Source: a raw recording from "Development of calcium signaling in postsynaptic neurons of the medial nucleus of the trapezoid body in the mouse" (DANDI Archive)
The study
The authors image calcium in neurons of the medial nucleus of the trapezoid body (MNTB), an auditory brainstem relay in which each neuron is driven by a giant glutamatergic synapse, the calyx of Held. Slices come from mice aged one day to three weeks, spanning hearing onset at about day 12, and receive transmitter receptor agonists or trains of electrical stimuli.

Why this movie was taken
It is one of many recordings made to compare receptor-driven calcium signals across ages, and was not chosen for what it shows. AMPA, an agonist of AMPA-type glutamate receptors, is applied to a slice from a female mouse, postnatal day 14. Application times and doses are not stored. Left: widefield GCaMP fluorescence (brighter when calcium rises), fixed contrast, not bleach-corrected. Right: dF/F against the first 40 s, with a rough linear bleaching correction tied to the last 40 s; dark grey is no change, black -11.6%, white +34.9%. Paired light and dark edges there suggest movement, slowly darkening cells may be bleaching, and bands or uniform shifts may be optical. Motion is uncorrected. 100 frames, about 6 s apart (every second raw frame), 0 to 594.8 s; pixels binned 4x4. Scale not recorded; the view may be rotated or mirrored.

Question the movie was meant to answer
Does calcium in MNTB neurons at this age change when AMPA is applied, and if so when, in which cells and for how long?

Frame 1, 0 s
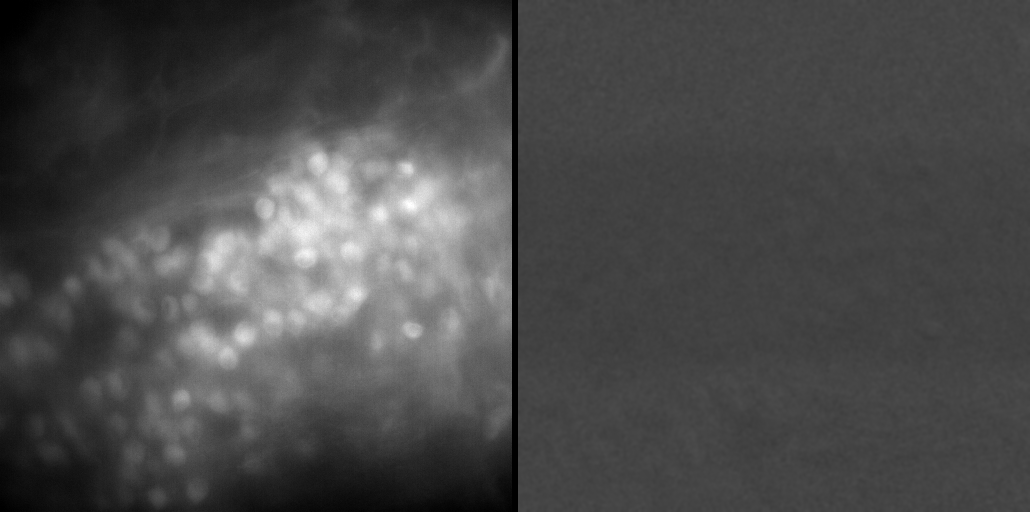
The MNTB's principal neurons are packed into an oblique band of round, GCaMP-expressing cell bodies, densest in one cluster and sparser at one end, beside dimmer tissue with faint fibre-like strands. In life, each neuron is driven by one calyx of Held, whose glutamate opens AMPA receptors on the soma so that it fires time-locked to sound and sends glycinergic inhibition to other auditory nuclei. The calyces themselves are not resolved here.

At P14, about two days after hearing onset, AMPA receptors in MNTB neurons are known to be largely fast, GluA4-rich types. Bath agonist bypasses the calyx and tests the postsynaptic cell directly: AMPA could depolarise it and open voltage-gated calcium channels, or let calcium in through GluA2-lacking receptors, while desensitisation, buffering and extrusion would limit the rise.

For now the neurons appear to be at rest, with dF/F almost uniformly near zero, though this frame belongs to its own baseline. Brightness differs between somata, which probably reflects expression and depth as much as resting calcium. Several cells have a brighter rim around a dimmer centre, consistent with GCaMP kept out of the nucleus and with intact cells, but not proof of health.

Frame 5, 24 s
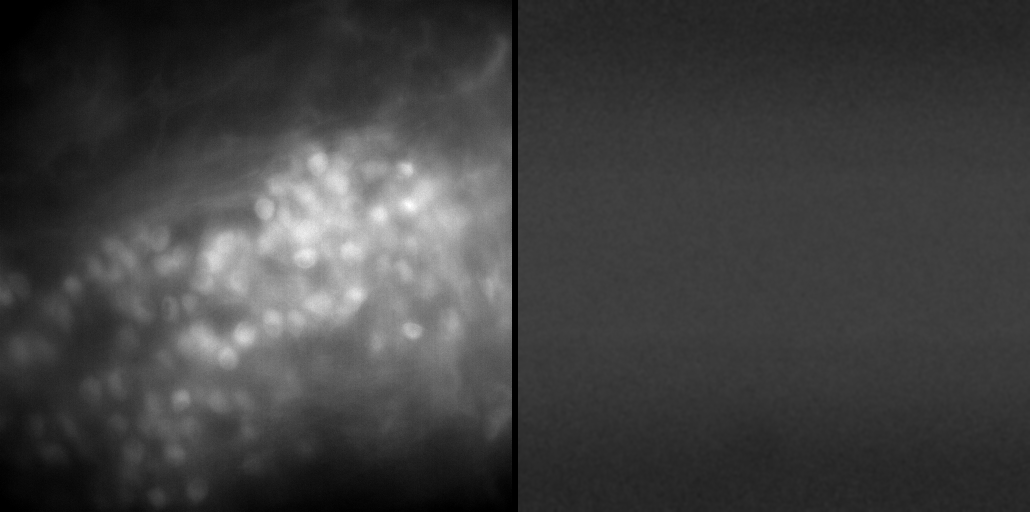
The MNTB neurons stay at rest: no soma brightens or dims on its own through 24 s, and each keeps its place and rim. The only dF/F change is a slight darkening in straight bands, from about 18 s, that crosses neurons and cell-poor tissue alike. Calcium in separate cells would not follow such edges, so this is probably a lighting or camera effect.

Quiet is plausible here. Slicing cuts the calyces off from the cochlear drive that reaches them through the cochlear nucleus, and MNTB neurons of this age are known to have strong low-voltage-activated potassium currents that hold them near rest and oppose repetitive firing. With little depolarisation, voltage-gated calcium channels would stay mostly closed. Isolated spikes could still be missed at one frame per 6 s.

Either AMPA has not yet reached the cells or it has not raised their calcium detectably; the unrecorded application time leaves both open.

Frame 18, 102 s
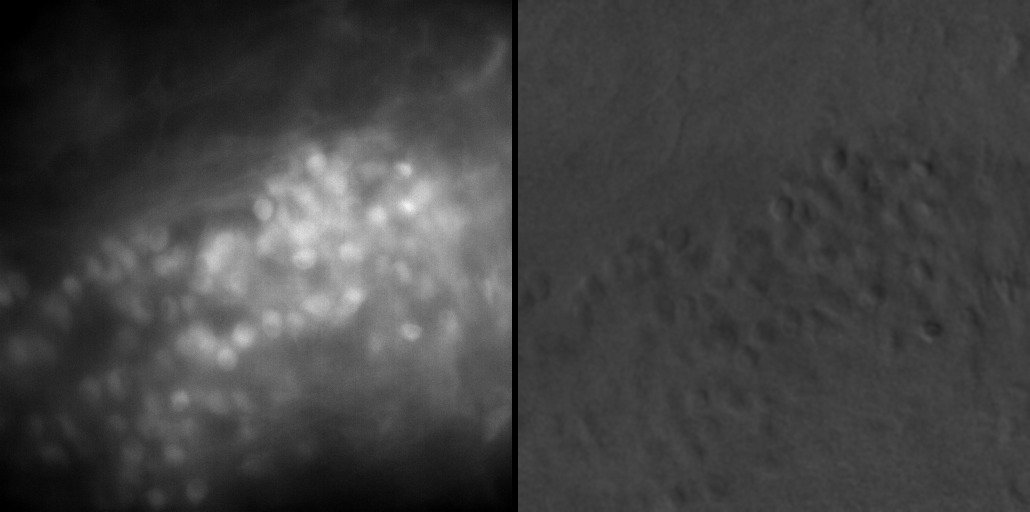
One MNTB neuron has fired a brief calcium transient while the population stays at rest. At 72 s a soma-sized patch on the band's upper margin, toward the sparser end, brightens as a whole; it is fading by 78 s and gone by 84 s. It has no dark partner edge and its neighbours do not follow, so calcium entry fits far better than movement. A spontaneous spike burst that opens voltage-gated calcium channels is the likeliest cause, with pumps and exchangers clearing the load within about 6-12 s. A single cell does not announce the drug.

The tissue is also moving. From about 48-60 s the somata acquire paired light and dark dF/F edges as the cells shift together by less than a tenth of a soma width. The slice is probably settling or drifting, so this does not time the drug either, and no soma visibly enlarges.

The neuron-rich band becomes slightly darker than the tissue beside it. Imperfectly corrected GCaMP bleaching explains this more simply than a shared fall in resting calcium.

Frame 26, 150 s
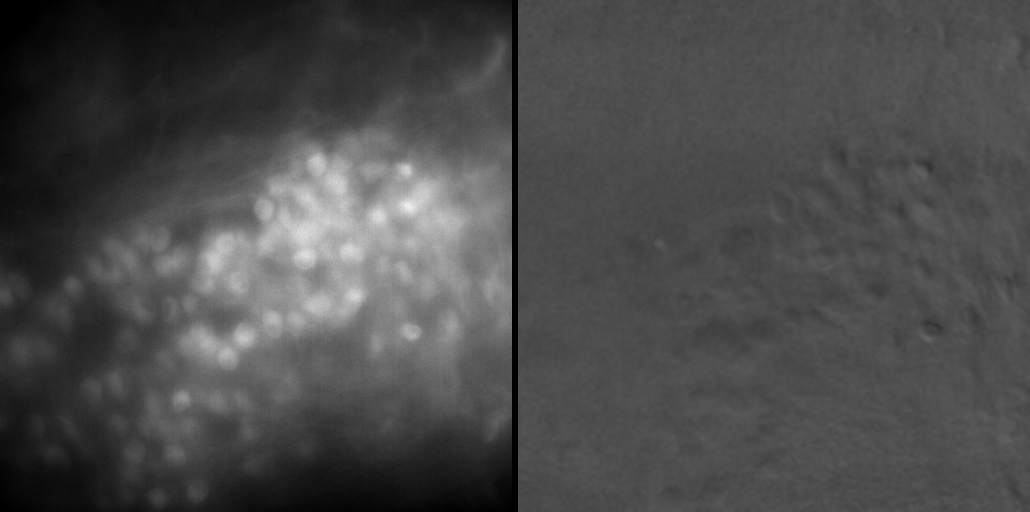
A second MNTB neuron gives a brief calcium transient, and then the whole field begins a small rise. At 132 s a soma-sized patch in the cluster along the band's lower edge brightens and is almost back to its surroundings by 138 s. It survives allowance for the tissue's shift, so it is probably one neuron's spontaneous firing, cleared within about 6 s. A fainter spot smaller than a soma toward the sparser end strengthens only gradually as the slice drifts, so it is not a secure calcium signal.

The slice jumps by about a fifth of a soma width at 114 s and is back by 120 s, then the paired edges change direction. A reversal that quick is mechanical rather than swelling.

From 144 to 150 s dF/F lifts by about 1-2% in the band and by a similar amount beside it at 150 s. Earlier flickers changed the field's margins but hardly touched the band, so this could be the start of a shared calcium rise; at this size an optical cause remains possible. The densest neurons do not rise above their surroundings.

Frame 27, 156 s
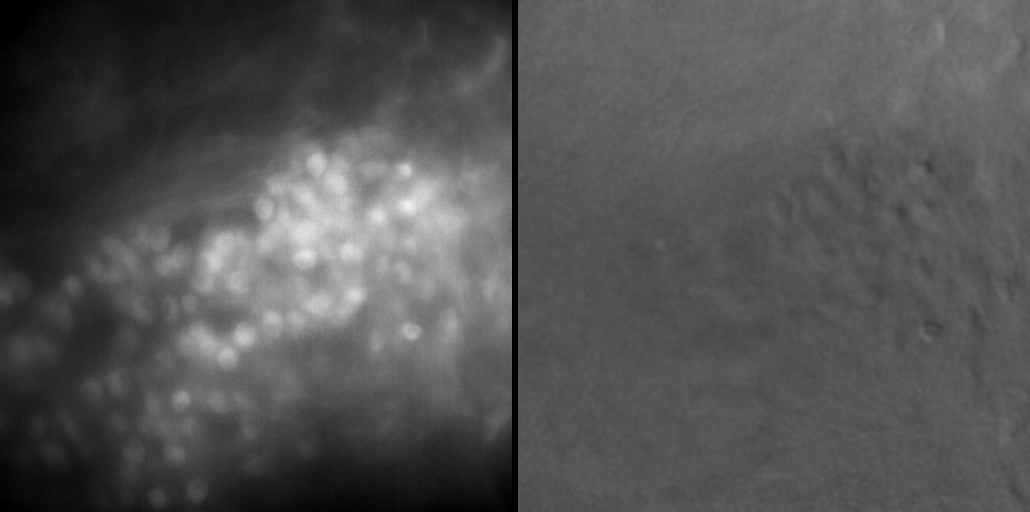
Calcium is now rising across the MNTB and the tissue beside it together, faster outside in relative terms. Between 150 and 156 s the cell-poor region along the band's upper edge climbs from about 3% to 7% dF/F, and a thin strand there brightens, while the band itself climbs from about 2% to 4%. Because the band starts much brighter, its absolute gain in GCaMP light is nearly as large. No soma stands out from its surroundings.

The steady climb since 144-150 s and the little-changed paired edges make a lighting flicker or simple sideways movement poor explanations. It may be the first sign of AMPA arriving: calcium could be entering GCaMP-expressing dendrites, axons, somata or glia through calcium-permeable AMPA receptors, which dominate at this synapse [PMC6961283], or through depolarisation-opened calcium channels. The source cannot be resolved, because widefield light mixes cells above and below focus and dim tissue is exaggerated in dF/F.

Clearer pale rims on a few edge somata could reflect slight focus change or early swelling. A real response should persist and grow.

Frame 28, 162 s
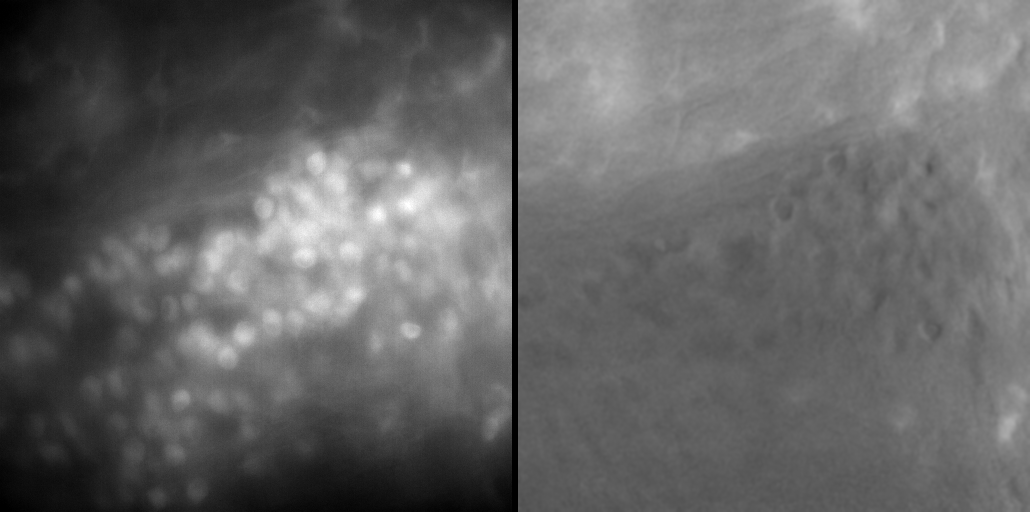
The response is now clear: calcium rises in the tissue around the MNTB and, less steeply, in the band itself. Within 6 s dF/F reaches about 15% across the cell-poor tissue beyond the band's upper edge, resolving into diffuse patches and thin, process-like strands, and about 7% in the band. Separate patches also brighten beside and below the dense end. The relative change steps down at the band's edge, but both sides are climbing together, which strengthens the case that AMPA has arrived.

Neurons and their processes are probably depolarising, with calcium entering through voltage-gated channels and calcium-permeable AMPA receptors; glia cannot be excluded.

No soma yet outshines the tissue around it. Low-voltage-activated potassium currents, receptor desensitisation and buffering could hold somatic calcium down, or the drug may reach these cells later; the band's bright baseline also makes its dF/F smaller. Darker centres inside pale rims in a few edge somata could reflect swelling, focus or brightening processes around them.

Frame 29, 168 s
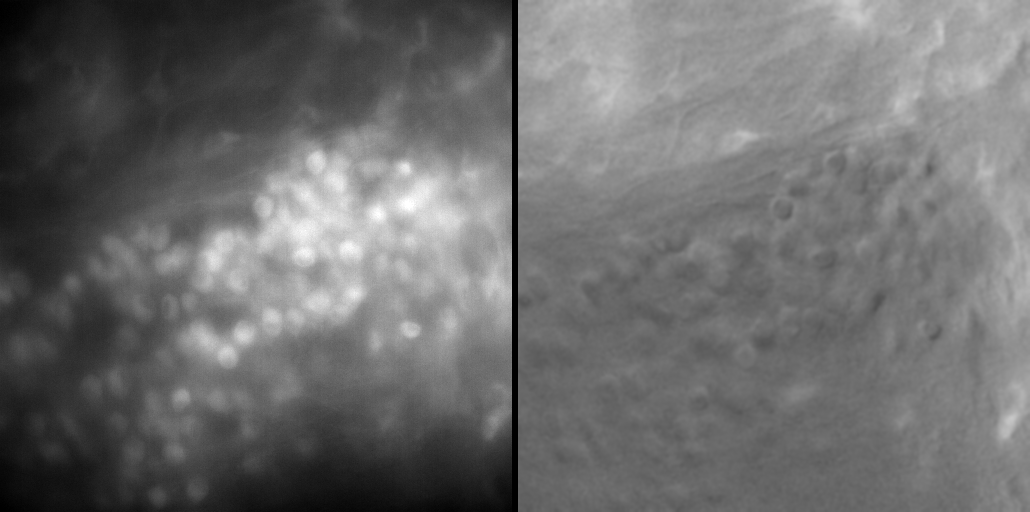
The response keeps building through the MNTB, but its principal neurons do not stand out from what surrounds them. By 168 s dF/F has reached about 9% in the band and about 17% in the tissue beyond its upper edge, where growth is slowing. In absolute terms the two have now gained about the same amount of GCaMP light, so the band's rise is not merely stray light from its neighbour. Several somata appear as discs darker than their surroundings, some with pale rims.

Calcium is probably rising in dendrites, axons, glia or neurons out of focus within the band. Blurred light from them adds a smaller fraction to a bright soma's baseline, so the dark discs do not show that somatic calcium has fallen; some of the somata may be sharing in the rise without exceeding it. A few somata, including one or two at the lower edge, look slightly paler, possibly an early response.

Fine streaks along the fibres and sharper soma edges show that the tissue is also shifting, perhaps through swelling, so the rims remain ambiguous.

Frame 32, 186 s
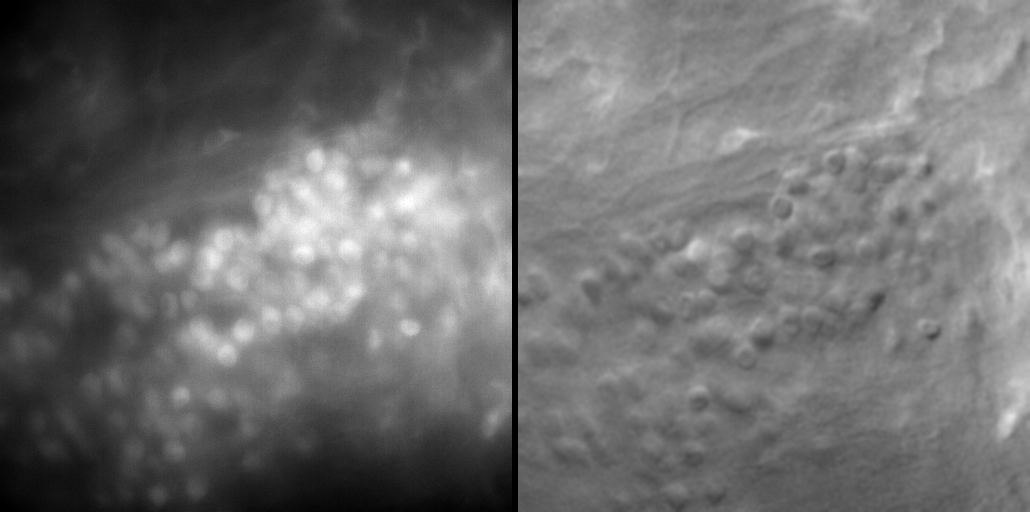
The shared calcium rise holds around the MNTB and still grows inside it, and the first neuron begins to stand out. Between 168 and 186 s the band climbs from about 9% to 11% dF/F. Beyond its upper edge the signal levels off near 16-17%, with a dip at 186 s that hits the field's margins but spares the band, so it is probably a lighting flicker rather than recovery. By 174 s the band has gained more GCaMP light in absolute terms than the tissue beside it. Continued depolarisation would sustain entry, while receptor desensitisation and extrusion could slow it.

In the band's middle, near its upper edge, one soma-sized patch brightens steadily from about 174-180 to 186 s. It stays bright when the tissue's shift is allowed for, so somatic calcium entry is likely.

Most somata do not exceed their surroundings. They gain paired edges because the cells creep together toward the responding tissue, by about a tenth of a soma width between 168 and 186 s. This slow creep accompanies the response, so ion and water entry may be swelling the tissue, but bath flow or drift would look similar and no soma enlarges measurably.

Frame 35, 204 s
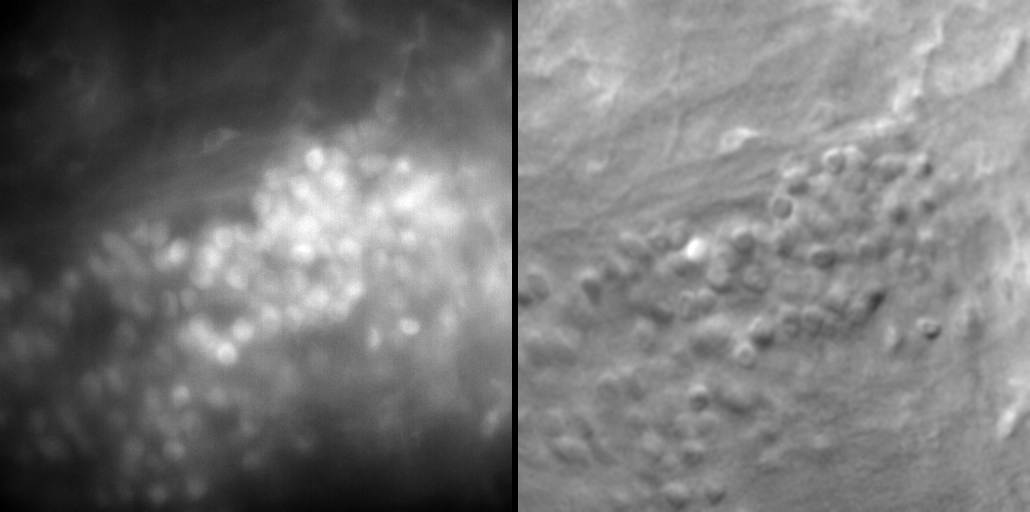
Two MNTB neurons now take on clear calcium loads, one lasting and one brief, while the shared rise continues. The soma-sized patch in the band's middle, near its upper edge, brightens sharply by 192 s, fills as a disc and levels off by 198-204 s, well above its surroundings. A soma at the band's lower edge brightens abruptly at 198 s and has already lost much of that gain by 204 s. Both remain when the tissue's shift is allowed for, so movement cannot explain them.

In the first cell, entry through depolarisation-opened calcium channels and calcium-permeable AMPA receptors is outpacing buffering and extrusion. The second behaves more like a short burst of firing whose calcium is soon removed. Differences in potassium currents, receptors or health could set them apart, and an unlabelled cell type is possible.

Most somata do not exceed the tissue around them, although the band's overall dF/F has reached about 13% and the tissue beyond it about 18%. Two oval patches below the dense end, bright from 162-174 s, have fallen back to the level around them, so the response is not uniform.

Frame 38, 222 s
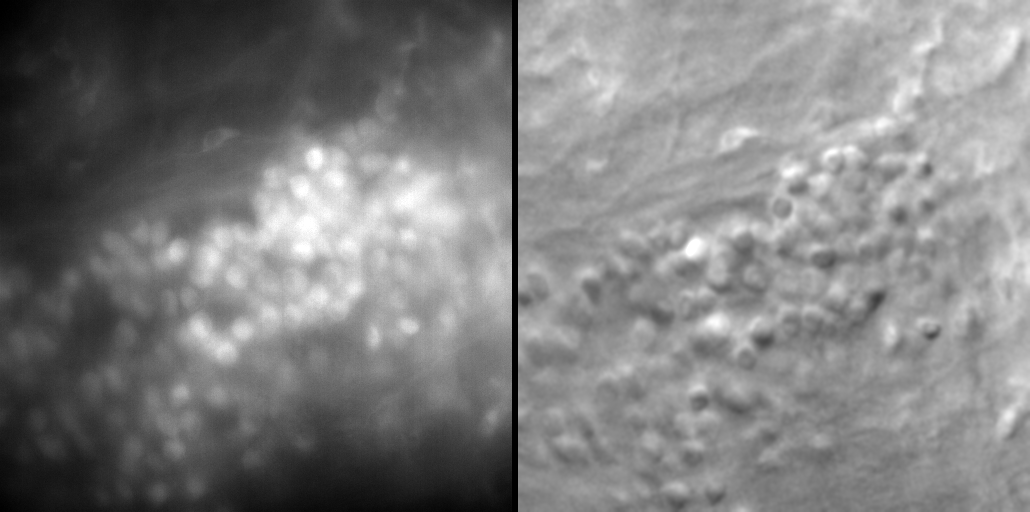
More MNTB cells are loading with calcium, about 30 s after the first, on top of a shared rise that is still growing. In the cluster along the band's lower edge, a soma-sized patch begins to brighten by 210-216 s and is clearly bright by 222 s. A patch at the upper margin of the dense cluster also strengthens from about 210 s. Both persist when the tissue's shift is allowed for, although soft outlines suggest cells slightly out of focus. The lower-edge soma that flashed at 198 s has faded to a pale ring.

The first cell stays bright, so its load has lasted at least 30 s, with entry still matching extrusion. Staggered onsets suggest that cells differ in when the drug reaches them, or in how long their potassium currents and calcium buffering hold out. Failing calcium control in damaged cells is also possible.

Most principal neurons do not rise above their surroundings. The tissue as a whole brightens further, to about 16% dF/F in the band and 20% beyond it, so net calcium entry has not ended.

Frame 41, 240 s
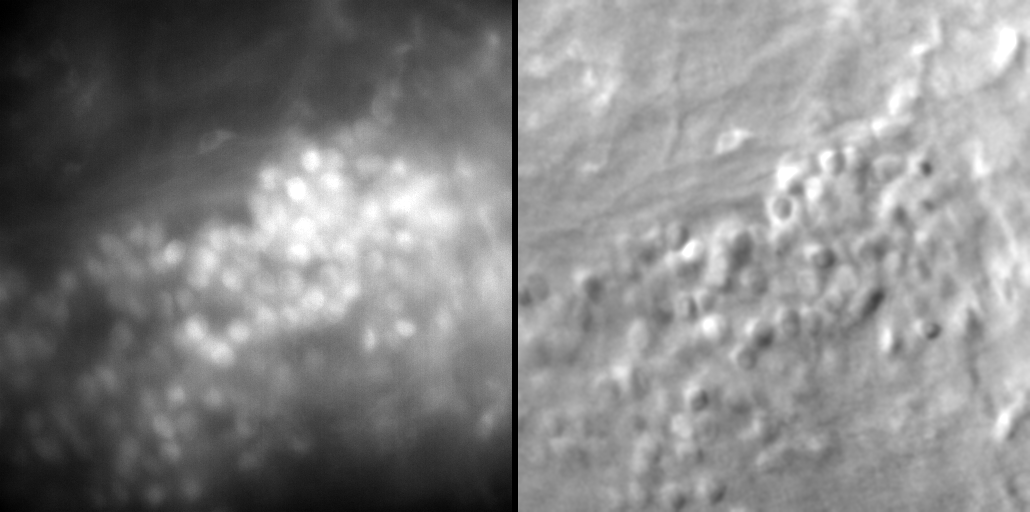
The shared calcium rise reaches its highest level so far at 234-240 s, nearly 19% dF/F in the band and 21% beyond its upper edge, while the few loaded MNTB cells keep their extra load. Entry has therefore outpaced removal for some 90 s since the first lift. Two soma-sized patches at the upper margin of the dense cluster brighten step by step to 234 s and stay bright afterwards, and a soma in the sparser tissue below the band brightens too. Most principal neurons still do not exceed the tissue around them.

Until 234 s the tissue creeps slowly toward the responding side. Then the cells jump together toward the sparser end by about a quarter of a soma width, and their paired edges turn to match. Bath flow or slice slippage suits such a step better than gradual swelling. The first loaded cell now looks smaller and patchier in place, so its present load is less certain; the lower-edge cell remains a compact bright disc. The sharper pale rim on one upper-edge soma appears with the jump, so it is not a secure calcium rise.

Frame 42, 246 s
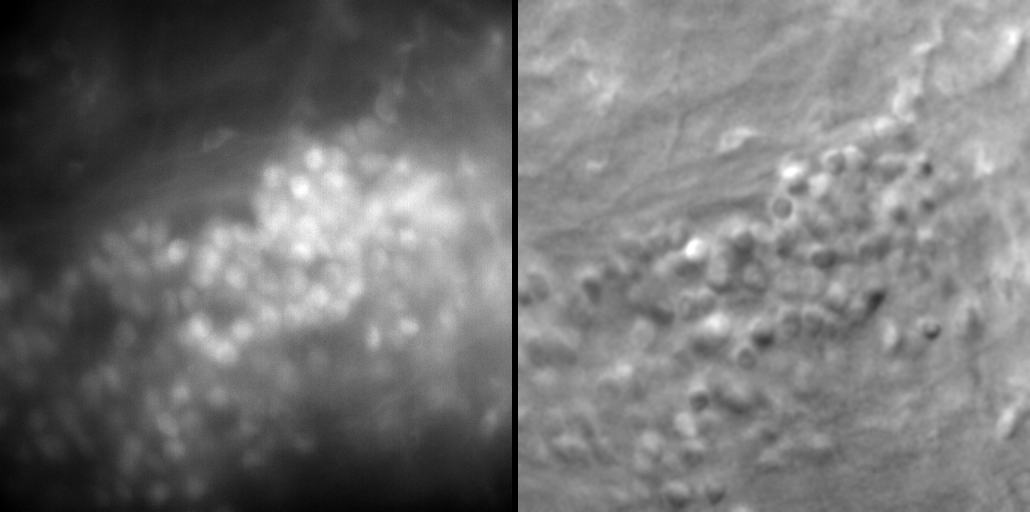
The shared calcium signal starts to fall just as the slice slips back, and the few loaded MNTB cells keep their extra load. By 246 s dF/F drops from nearly 19% to about 14% in the band and from 21% to about 17% beyond it, the first clear fall since the rise began. Receptor desensitisation or drug washout would let removal overtake entry, but part of so large a drop in one frame may come from the simultaneous movement and focus change.

The somata have moved together toward the dense end, undoing most of the 240 s jump. A reversal within about 6 s fits bath flow or mechanical slippage and argues against swelling as the cause of this step.

The first loaded cell is again a compact, bright disc, so its patchy look at 240 s was positional and its load has lasted about a minute. The lower-edge cell and the upper-margin patches also stay raised above their surroundings, so entry probably continues there or extrusion is slow. Most principal neurons look like discs level with or slightly darker than the tissue around them. The rimmed upper-edge soma keeps its size as its rim thins, so that rim was partly displacement.

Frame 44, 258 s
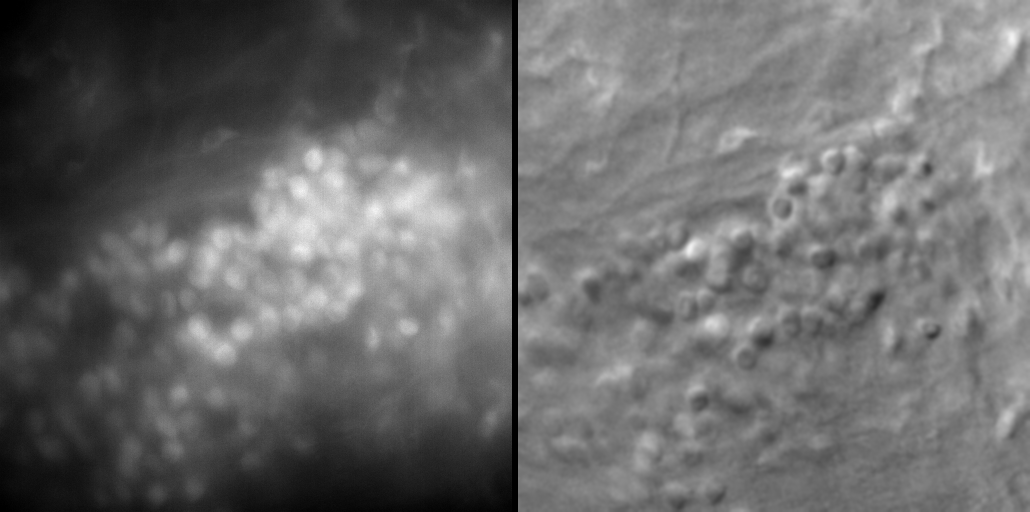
Calcium is now ebbing across the MNTB and its surroundings, and the loaded cells are starting down too. From 246 to 258 s dF/F falls step by step from about 14% to 11% in the band and from 17% to 14% beyond it, with little further displacement, so the drop at 246 s was the start of a real decline. Receptor desensitisation, drug washout or calcium-channel inactivation would reduce entry and let pumps and exchangers gain ground. A focus change could contribute, since the decline is so widespread.

The first loaded cell and the brighter upper-margin patch are still raised but weaker, while the lower-edge cell fades less. These cells may clear calcium at different rates, although the fading background light lowers them all. Strands above the band remain above the tissue around them.

Most principal somata have risen and fallen with their surroundings without standing out. One pale disc in the sparser tissue below the band strengthens against the ebb. The rimmed upper-edge soma keeps its dark centre and its size, so neither an extra calcium load nor swelling is evident there.

